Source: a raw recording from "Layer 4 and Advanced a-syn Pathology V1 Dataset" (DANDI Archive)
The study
Alpha-synuclein preformed fibrils, which seed Lewy-like aggregates, were injected into mouse primary visual cortex (V1), and neuronal calcium was imaged there in vivo months later. The Scnn1a-Cre:GCaMP8s mice serve to follow layer 4 at 3-6 months after injection.

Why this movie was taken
It is one of many runs in the collection, not chosen for what it shows. It is a visual stimulation run (labelled DG, read as drifting gratings) in a live mouse 4 months after injection; the file does not say whether this mouse got fibrils or was a control. Two-photon imaging of GCaMP8s, targeted mainly to layer 4 excitatory neurons; it brightens when they fire and does not label aggregates. Left: fluorescence, fixed contrast. Right: same field, dF/F above each pixel's 30th percentile in this clip, 0% (black) to +72% (white); fine speckle is noise, embossed edges are tissue motion. Excerpt of raw frames 483-1082 of 1500, recorded at 10 Hz, 4 averaged per frame (0.4 s), 59.6 s in all; rigidly aligned and smoothed, no bleaching correction stated. Stimulus times and spatial scale are not recorded; the view may be rotated or mirrored.

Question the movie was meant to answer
During a visual stimulation run, does calcium in labelled V1 neurons change, and if so in which cells, when, and how far together?

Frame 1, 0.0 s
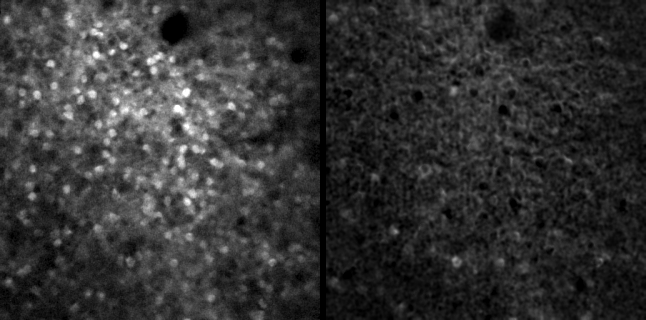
These are mainly layer 4 excitatory neurons of mouse primary visual cortex, seen in the living animal through GCaMP8s. Their small, round cell bodies lie densely packed in a glowing neuropil of dendrites and axons; the large unlabelled gap is probably a blood vessel cut across. In mouse V1, layer 4 is a major target of visual thalamic input and passes that drive to other layers. Spikes open voltage-gated calcium channels, and calcium bound by GCaMP8s raises its fluorescence quickly, then decays over a few hundred milliseconds or longer as calcium is cleared. Gratings should therefore recruit neurons according to their tuning, and the study asks whether alpha-synuclein pathology alters such activity. This mouse's treatment is unknown, and aggregates are not visible.

At this moment the network is mostly quiet. Many somata are bright in raw fluorescence, but that reflects expression and resting calcium as well as firing; few stand out in dF/F. A handful of scattered cells are modestly raised, some as rings, as expected if indicator fills the cytoplasm and spares the nucleus. Several soma-sized spots sit at or below their own baseline, so those neurons are probably more active at other times. Neither a shared population response nor stimulus timing can be read here.

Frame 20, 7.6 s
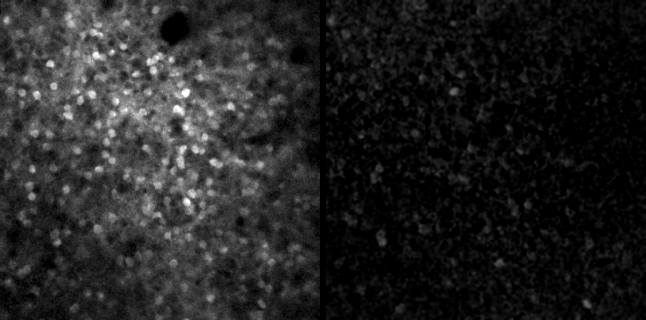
Layer 4 firing stays sparse and brief here, with different small sets of cells rising at different moments and no sustained population response. The clearest burst is in a neuron far from the vessel: its calcium is only slightly raised at 4.0 s, peaks at 4.8 s, roughly halves by 5.6 s and is a weak residue by 6.4 s, as expected when a short spike burst ends and calcium is cleared. At 5.2 s a few other separated somata also brighten, one of which had already flared at 0.4 s, so some probably share input, possibly a grating they prefer, but stimulus timing is unknown. One neuron nearer the vessel is modestly raised at most moments, including now, suggesting repeated or prolonged weak firing.

Neuropil also lifts across the field by about 10-15% for a frame at a time, at 2.8, 4.4 and 5.2 s, and is near baseline again by 5.6 s, so brief shared input to dendrites and axons is plausible. The somata that look dark at 5.2 s keep their raw fluorescence while the neuropil around them rises. They are therefore best read as well-labelled but silent neurons outlined by active neuropil, although a small depth shift is not excluded.

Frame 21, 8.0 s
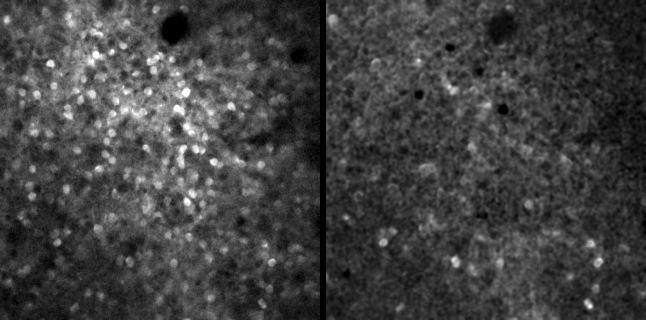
The layer 4 network shifts within 0.4 s from near quiet to a widely shared, moderate calcium rise. Neuropil brightens by about 16% almost evenly across the field, about as far as in its brief lift at 5.2 s. Dendrites and axons receiving common input would produce this; a grating onset or a change in arousal could drive it, but neither is recorded. In layer 2/3 of mouse V1, neuropil calcium is known to fluctuate coherently over at least 200 µm (PMC5519560), so a field-wide rise need not mean that most somata fire.

Somata join unevenly. Several neurons far from the vessel stand well above the neuropil: some were already raised at 7.6 s and strengthen, while others are newly bright. This fits selective firing on top of a shared drive.

A few somata do not share the rise and look dark. Most of them keep their raw fluorescence, and the tissue is displaced sideways less than usual at this moment, so they are probably unresponsive neurons silhouetted by active neuropil rather than cells moved out of focus. A fast change in illumination cannot be ruled out as part of the field-wide rise.

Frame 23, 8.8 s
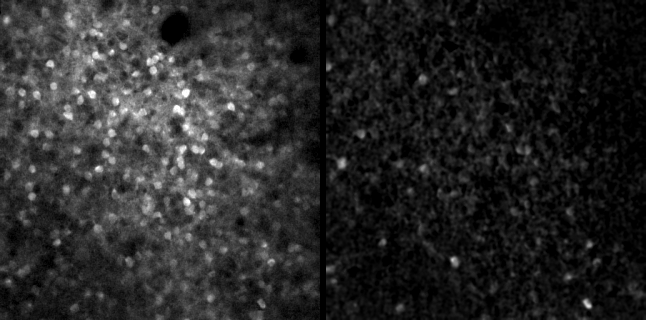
The shared calcium rise is brief. Neuropil stays raised at 8.4 s, then falls most of the way to baseline by 8.8 s. Indicator decay after common synaptic input ends could do this. Many cells near the vessel show paired bright and dark edges at 8.4 s, but the displacement behind them is a small fraction of a soma and no larger than in many quiet moments, so it does not explain the rise or its end. Whether the mouse moved cannot be told from it.

Individual layer 4 neurons outlast the neuropil, which supports real, cell-specific firing. Far from the vessel, two stay clearly raised through all three moments, probably from continued spiking, while several of their neighbours weaken. Another neuron, near the edge of the field, is raised at 8.4 s and stands out at 8.8 s, as do a few scattered others. Active cells thus differ in timing even around a shared event; without stimulus times, tuning cannot be assigned.

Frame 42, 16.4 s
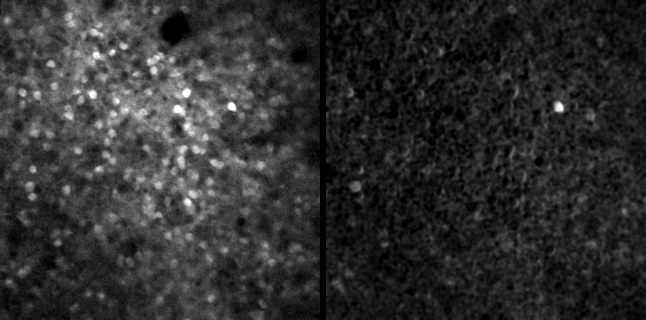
The layer 4 network first falls quiet, then different small sets of neurons fire in turn. At 10.0 s somata and neuropil sit near or below baseline, so the earlier shared calcium rise has cleared. By 14.0 s several separate cells are raised, including a loose group far from the vessel, but most have faded by 15.2 s. One neuron on the vessel side, only weakly raised at 14.0 s, is strong at 15.2 s and still strong at 16.4 s while most others are dim. It also brightens in raw fluorescence, and since its calcium stays high longer than one burst would leave it, it probably keeps spiking. A preferred grating could drive this, but recurrent input or arousal could too.

Neuropil does not climb steadily but flickers: it is well below baseline at 11.6 s, clearly raised at 12.4 s, raised again at 15.2 s and low at 16.0 s. Brief shared input is the likeliest source. The vessel-side neuron holds its calcium through the dip at 16.0 s, so its firing does not simply follow that input. One soma raised at 11.2 and 15.2 s is dark at 16.4 s, so dark cells need not be unresponsive: some are probably between bursts.

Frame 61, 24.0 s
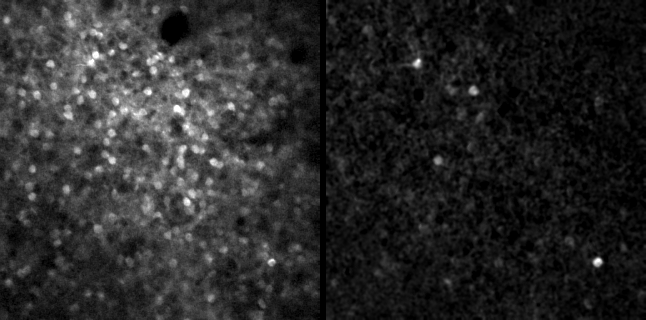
The layer 4 network hands activity from one long-firing neuron to a new sparse set. The vessel-side neuron strong since 15.2 s stays high through 20.0 s, then falls stepwise to near baseline by 22.0 s. It has been raised for about 7 s in all, far outlasting a single burst's calcium, so it probably kept spiking. At 18.8 s short dendrites stand out around its soma, consistent with calcium rising there too. Neuropil flickers up modestly at 18.0 and 19.6 s but is at or below baseline at 18.4, 18.8 and 20.0 s while this neuron stays high, so its firing did not need a strong local population rise. A long preferred grating or an internally sustained state could explain it.

Other neurons fire briefly meanwhile: at 20.4 s the far neuron that burst at 4.8 s flares again for about a second. By 24.0 s at least four separated neurons are clearly active, one of them with a visible process. They may share input, but neuropil rises only slightly.

The soma that was dark at 16.4 s is weakly raised again by 18.0 s, which fits intermittent firing, although a small depth shift remains possible.

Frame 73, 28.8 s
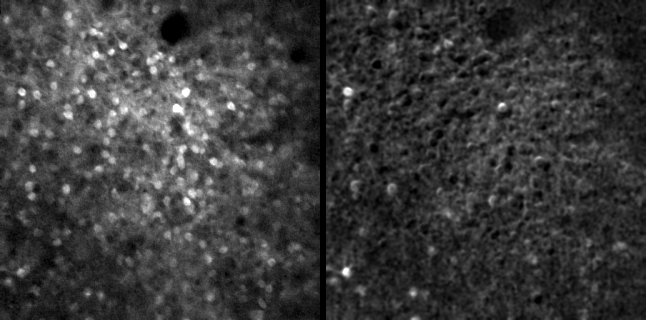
The layer 4 network falls quiet, then shows a broad calcium rise with strong firing in a few new neurons. The set active at 24.0 s fades by 24.8 s: one neuron is back near baseline while three keep weak residual calcium, consistent with bursts ending and clearance. Neuropil is then below baseline, so shared drive is probably low.

Neuropil only flickers at 25.2 and 26.4 s, then climbs from near baseline at 28.0 s to about 12-15% above it at 28.8 s. Common synaptic input or arousal could cause this. Paired bright and dark soma edges show that the tissue is also displaced more than usual, so the mouse may be starting to move; the somata that look dark nevertheless keep their raw fluorescence, so loss of focus is not the main source.

The firmest spiking evidence comes from two neurons far from the vessel, both brighter in raw fluorescence. One surges abruptly from baseline at 28.0 s through 28.4 s; the other, with a visible process, was weakly raised at 26.4 and 27.2 s. A third, in mid-field, was raised at 27.2 s but dim at 28.0 s; its crescent-shaped signal now could be partly motion.

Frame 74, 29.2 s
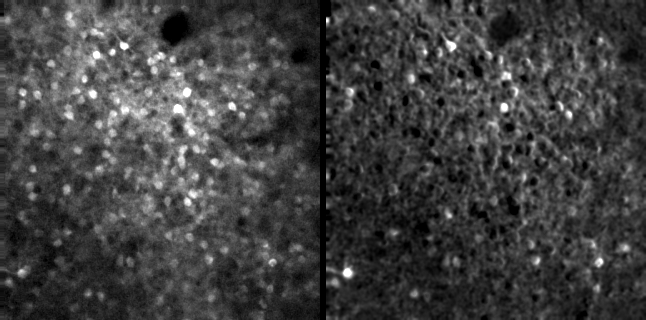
The layer 4 network is raised broadly while the tissue moves, probably because the mouse moved, so the many new edges and crescents here cannot be read one by one as firing. Near the vessel, many somata turn into bright crescents beside dark gaps, which sideways displacement explains, and thin processes come into view, which a small depth shift could explain. Yet the somata that look dark keep their raw fluorescence while the neuropil around them rises by about 15%. They are therefore mainly silent cells outlined by active neuropil, and the shared rise is not simply tissue leaving focus. Movement-related arousal or visual drive could accompany the motion; in mouse V1, locomotion is known to raise pyramidal cells' visual responses (PMC5030095).

Several neurons are good candidates for firing. The one with a process, far from the vessel, stays strongly raised. The mid-field soma that was a crescent at 28.8 s is now filled and nearly twice as far above baseline. Another soma near the vessel strengthens along with its process, and a neuron far from the vessel climbs steeply from near baseline. The abrupt burst far from the vessel has begun to fade, as calcium clearance predicts.

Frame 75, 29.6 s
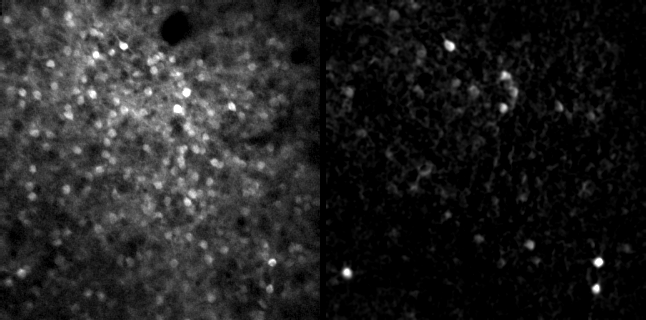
The layer 4 network drops back within 0.4 s to a quiet background with a few strongly active neurons. Neuropil falls to baseline or below, and the dark somata disappear with it, as they should if they were silent cells visible only against raised neuropil. The tissue has not simply returned: it is still displaced, and part of the pattern it showed at 29.2 s remains. Falling shared input with rapid calcium clearance is therefore the better explanation, although a change in illumination cannot be excluded for so quick a fall.

The neurons that remain raised are good evidence of spiking. The one with a process far from the vessel stays strong, as does the process-bearing soma near the vessel. On the far side, one already raised neuron strengthens and its neighbour, moderate at 29.2 s, becomes bright; both also brighten in raw fluorescence. The mid-field soma has weakened but remains raised, consistent with residual calcium after a burst or with weaker continued firing. Several nearby bright edges shrink or vanish, so those were probably mostly motion.

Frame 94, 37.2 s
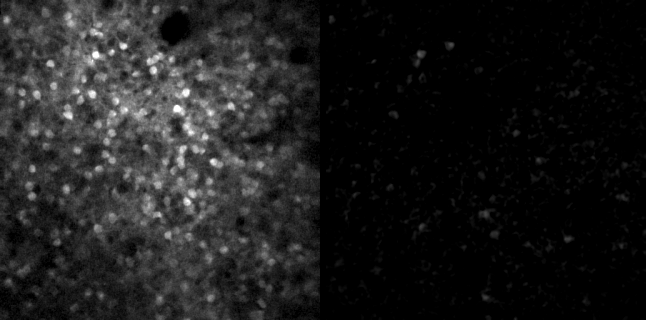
The layer 4 network holds its largest coactive set so far, then falls nearly silent. From 30.4 to 32.4 s a dozen or so neurons are raised together, against about five at most moments. The three bright neurons far from the vessel stay strong, several others join for a second or two, and the mid-field neuron, down at 30.0 s, surges to the top of the display. Embossed edges show continued displacement, but neuropil stays near baseline, so displacement alone does not make neuropil glow and this is firing in selected cells. A shared preferred grating or movement-related arousal could drive it.

Two of the three far neurons drop sharply by 33.6 s; the third lasts until about 34.4 s. The mid-field neuron fades stepwise from 32.8 to 35.2 s, slower than one burst's decay, so its firing probably tapered. Another neuron, on the vessel's side of the field, fires almost alone at 34.4-34.8 s while most neuropil is dark; strong local population drive was evidently not needed.

Neuropil rises modestly and diffusely at 36.0 s with little embossing, so weak shared input is plausible. By 37.2 s it is at or below baseline, with only faint somata left.

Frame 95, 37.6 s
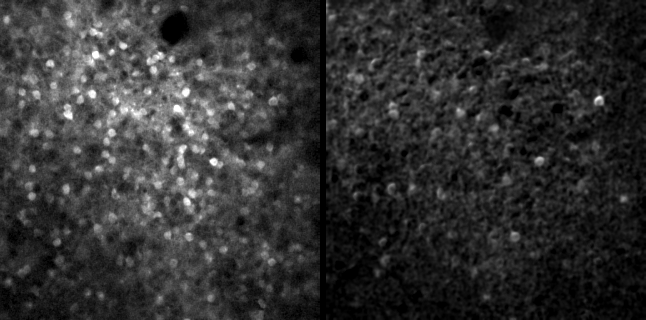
The layer 4 network swings within 0.4 s from near silence to a broad but modest calcium rise, as abrupt as the onset at 8.0 s but roughly half as large. Neuropil brightens across most of the field, more on the vessel's side than far from it, so common input to dendrites and axons is plausible. Many somata show crescents beside dark patches, but the displacement is ordinary for this recording, and the dark somata keep their raw fluorescence while their surroundings brighten. They are probably silent cells; movement of the mouse is not shown by this frame.

The best evidence for new spiking is in one neuron off to the side of the vessel: its whole soma surges from near baseline and brightens in raw fluorescence too. Two other separated neurons farther from the vessel are moderately raised, as filled spots rather than crescents, so they may be firing as well; one of them is the neuron that fired almost alone at 34.8 s. Other neurons with weak calcium at 37.2 s do not lead this rise, so a mostly different small set is probably recruited.

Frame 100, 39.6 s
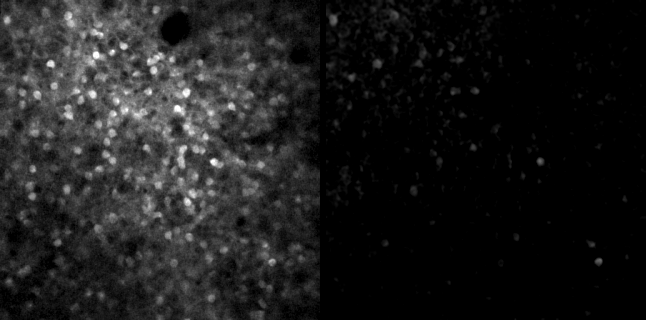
The layer 4 network quickly loses its broad calcium rise, then a few neurons fire in a small, brief cluster of events before near silence returns. Neuropil drops evenly across the field by 38.0 s and recovers weakly by 38.8 s, slightly more far from the vessel. By 39.6 s it is below baseline almost everywhere, least so on the vessel's side. These gradients are smooth across the field, so regional differences in shared input are as plausible as tissue movement.

The neuron that surged to the side of the vessel falls sharply by 38.0 s and is nearly gone by 38.8 s, as expected after a short spike burst. Two close neighbours far from the vessel rise at 38.8 s, peak together at 39.2 s and then fade, one lingering, so they may share input; the lingering one is the neuron that was strongest at 24.0 s and strong again around 30-32 s. The neuron that fired almost alone at 34.8 s, raised again at 37.6 s, dims, flares at 39.2 s and weakens within 0.4 s, probably from another burst. It thus fires repeatedly while its neighbours are mostly quiet.

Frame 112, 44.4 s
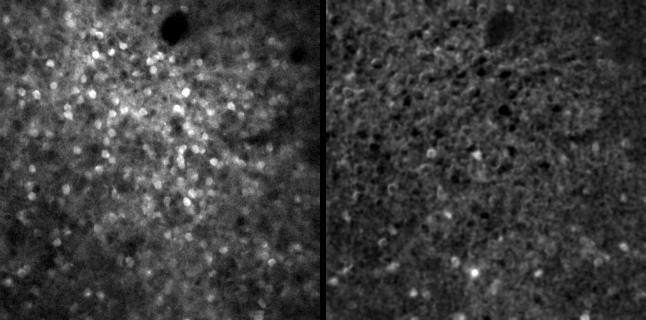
The layer 4 network runs through one mild shared calcium rise with neurons firing in turn, nearly falls silent, then rises abruptly again. Neuropil brightens by 40.4 s with little embossing, flickers, and sinks well below baseline by 43.6-44.0 s. Weak common input, visual or arousal-related, is plausible for this slower wave.

Within it, a process-bearing neuron far from the vessel flares at 41.2 s. A different one, dim until then, peaks at 42.0 s and weakens over 1.6 s, so its spiking probably tapered; a neuron beside the vessel peaks at 42.4 s. The process-bearing neuron is raised again at 43.6 s, when almost everything else is dark, so it can fire without strong local population activity.

At 44.4 s neuropil swings from its lowest level to about 15% above baseline across the field. Many somata near the vessel look dark or edged, but the dark ones keep their raw fluorescence, so they are probably silent cells outlined by active neuropil. Movement may add to the picture without explaining so even a rise. The strongest signal, a compact spot far from the vessel, jumps from baseline and also brightens in raw fluorescence, so it is probably a spike burst.

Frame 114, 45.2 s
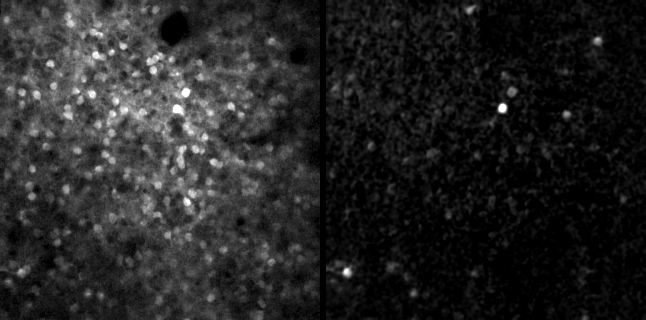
The layer 4 network drops from the broad rise to near baseline, leaving a few separated neurons strongly active. Neuropil is highest at 44.8 s, then falls within 0.4 s to about baseline as the dark somata vanish with it. Fading shared input and calcium clearance could do this; displacement differs little between the two moments, so a return of the tissue to its usual position does not readily explain it, and a change in illumination remains possible.

The clearest spiking is in the mid-field neuron that fired from about 29 to 35 s. It is at baseline at 44.4 s, far above it at 44.8 s and at the top of the dF/F display by 45.2 s, while the background collapses; its raw image is too bright on this display to confirm the change. A faint process beside it may also carry calcium. Its close neighbour rises with it at 44.8 s but is already declining at 45.2 s, so they may share an onset. A neuron far from the vessel, the process-bearing one active around 29-32 s, strengthens at 44.8 s and stays bright, while another to the side of the vessel is already weakening.

The compact spot from 44.4 s fades through 44.8 s to near baseline, consistent with a short burst.

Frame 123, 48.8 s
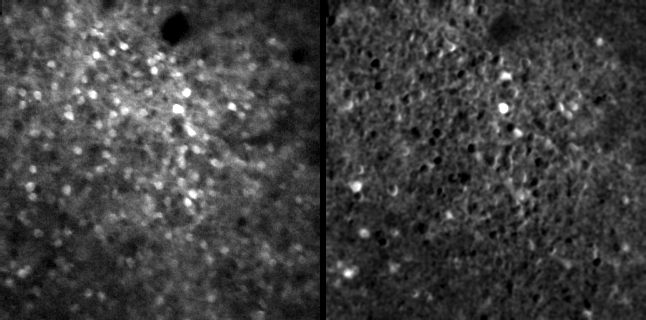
One layer 4 neuron keeps firing while the network around it alternates between near silence and brief broad rises. The mid-field neuron that surged by 45.2 s stays strongly raised in every view to 48.8 s. This far outlasts a single burst's calcium and persists while neuropil is below baseline at 46.8-47.2 s, so it probably spikes repeatedly, driven by a long preferred grating or recurrent input. Its close neighbour fades by 45.6 s, which weakens my suggestion of shared input.

Another neuron nearer the vessel rises from 46.4 s and remains raised, while the process-bearing one far from the vessel dips at 45.6-46.0 s and recovers by 46.4 s, consistent with renewed spiking. A different soma, the one that flared at 41.2 s, is bright at 45.6 s and again at 47.6 and 48.8 s, so it too fires in repeated bursts.

Neuropil rises at 47.6 s, collapses by 48.0 s, and is higher at 48.8 s. Crescents show that the tissue moves at 48.8 s, probably with the mouse, but most somata that look dark keep their raw fluorescence, so shared input, perhaps linked to movement or arousal, is plausible alongside the motion. Several newly bright somata may be firing or refocused.

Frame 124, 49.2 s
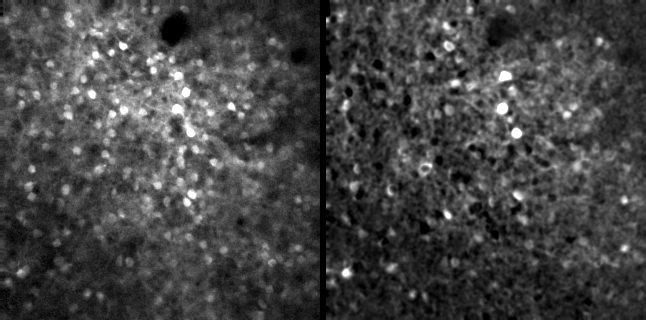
Three neighbouring layer 4 neurons are now strongly active together, while the tissue is still moving. The long-firing mid-field neuron stays bright, now beyond 4 s. The soma nearer the vessel and another on the opposite side of the mid-field neuron climb from partial signal at 48.8 s to filled and very bright, and both brighten in raw fluorescence. New spiking probably explains much of this, with shared visual or recurrent input possible, but restored focus could add to it. A thin process beside the vessel-side soma also lights up, consistent with dendritic calcium or a depth shift.

Elsewhere, one soma's bright crescent flips to its opposite edge, so the tissue has probably swung back sideways. Many somata remain dark, and a new ring-shaped soma could be firing or refocused. Two neurons raised at 48.8 s on the far side of the field have faded, while the one farthest from the vessel stays bright. Neuropil is patchy rather than uniformly raised, arguing against common drive alone.

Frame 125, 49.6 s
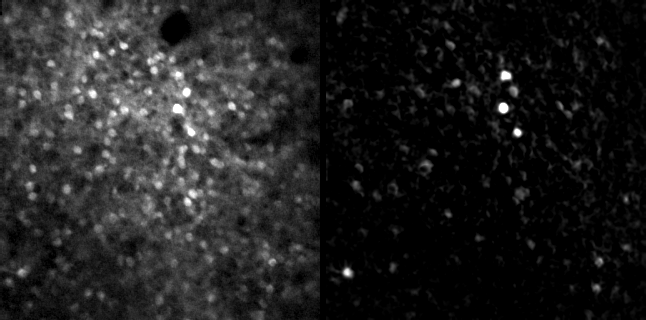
The layer 4 network drops within 0.4 s to near silence around a few neurons that keep firing. Neuropil falls to baseline or below almost everywhere, and the dark somata vanish with it, as expected if they were silent cells seen only against raised neuropil. The tissue is still displaced, by about as much as before and in the opposite sideways direction, and much of its 49.2 s pattern remains. The collapse is therefore better explained by fading common input and calcium clearance than by the tissue returning, although a change in illumination cannot be excluded.

The three neighbouring neurons stay far above baseline through this drop, so firing is likelier than a focus change for the two that climbed at 49.2 s. The long-firing mid-field neuron stays at the top of the display, which would hide a small decline; the one on its far side from the vessel shrinks slightly and may be starting to fade. The neuron farthest from the vessel also stays bright. Such selective activity could reflect shared grating preference or recurrent input.

The thin process beside the vessel-side soma disappears although that soma stays bright, so the process was probably raised neuropil or a fibre briefly in focus rather than its own dendritic calcium. The ring-shaped soma dims sharply, through the end of a burst or a small focus change.

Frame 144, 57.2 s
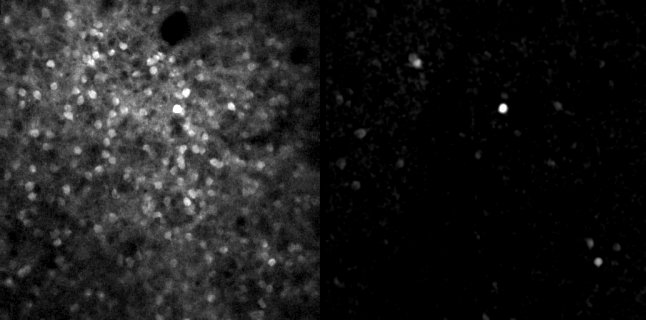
The layer 4 network returns to near silence while one neuron holds high calcium. The mid-field neuron stays strongly raised in every view, now about 12 s after its surge and even with neuropil well below baseline at 53.6 and 54.8 s. Repeated spiking is likelier than impaired clearance, because this same neuron emptied within about 3 s after its bout around 30-32 s, but the capped dF/F display could hide a slow decline.

Its two active neighbours weaken by 50.8 s and are almost gone by 53.6 s, so the shared preference I suggested does not explain its persistence. The vessel-side neuron that fired from 14 to 21 s is intense again at 50.8 s, then fades over about 4 s. From 50.8 to 52.4 s ten or more neurons are raised together, many of them also in the set of 30.4-32.4 s, so a group may be recruited again by a repeated stimulus or a similar state.

Neuropil rises by 52.0 s, collapses by 53.6 s and rises again at 56.0-56.8 s. With that second rise, the process-bearing neuron active at 24.0 s flares with radiating processes, consistent with dendritic calcium, then weakens. The neuron far from the vessel that was strongest at 24.0 s was already active at 54.4-54.8 s, before this rise, and is weaker now.

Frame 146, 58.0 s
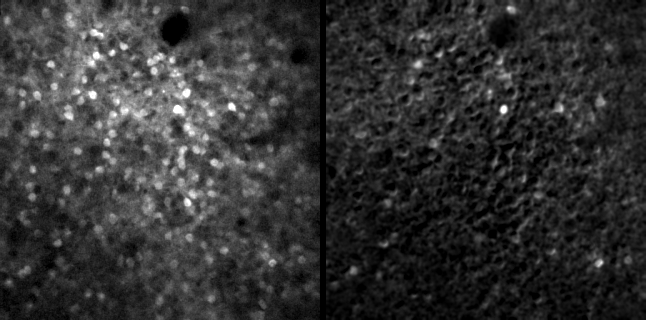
The layer 4 network leaves near silence for another broad, modest calcium rise, accompanied by movement. Neuropil only comes back toward its usual level at 57.6 s, well within its ordinary flicker, then rises above it by 58.0 s, more on the vessel's side than far from it. Sideways displacement is large at 58.0 s and explains the edged somata. Somata that look dark keep their raw fluorescence, so displacement need not account for the neuropil rise; shared input or arousal with movement is plausible, and no sign shows that it began before the tissue shifted.

The mid-field neuron stays strongly raised, now about 13 s after its surge. Its signal narrows slightly at 58.0 s, which fits displacement at least as well as falling calcium.

The strongest neuron far from the vessel dims at 57.6 s and recovers by 58.0 s, as does the process-bearing one nearer the vessel, through renewed firing or refocusing. Another, past the mid-field neuron, rises at 57.6 s from silence, before the main shift, and fades over about a second, making a short burst plausible.

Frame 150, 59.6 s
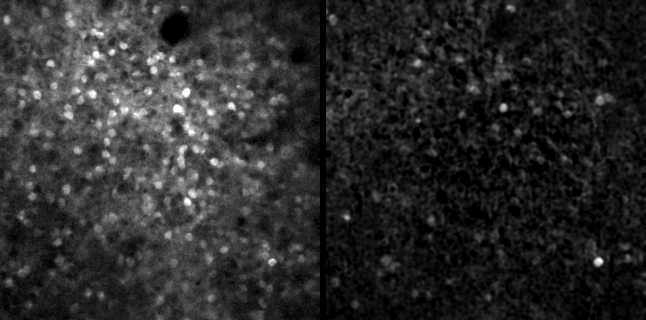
The layer 4 network falls quiet, shows one more brief neuropil rise, and ends with activity in a few neurons. Neuropil falls to baseline by 58.4 s as the paired soma edges vanish, so motion and the shared rise end together and cannot be ordered here. It lifts again at 59.2 s, more strongly on one side of the field and with little displacement, and is lower by 59.6 s; weak shared input is plausible.

The mid-field neuron stays strongly raised through 59.2 s, then dims clearly at 59.6 s while its soma remains round. After about 14 s, its spiking may be tapering. A fall this quick, like its decline after 32.4 s, makes impaired clearance less likely, but one frame cannot exclude a depth shift.

The neuron far from the vessel that was strongest at 24.0 s is strong at 58.4 s, weaker through 59.2 s, and surges again by 59.6 s, also in raw fluorescence, probably from separate bursts. A ring-shaped soma on the vessel side is raised at 58.4 s and much weaker by 58.8 s. These neurons differ in timing, but without stimulus times neither tuning nor a pathology effect can be inferred.

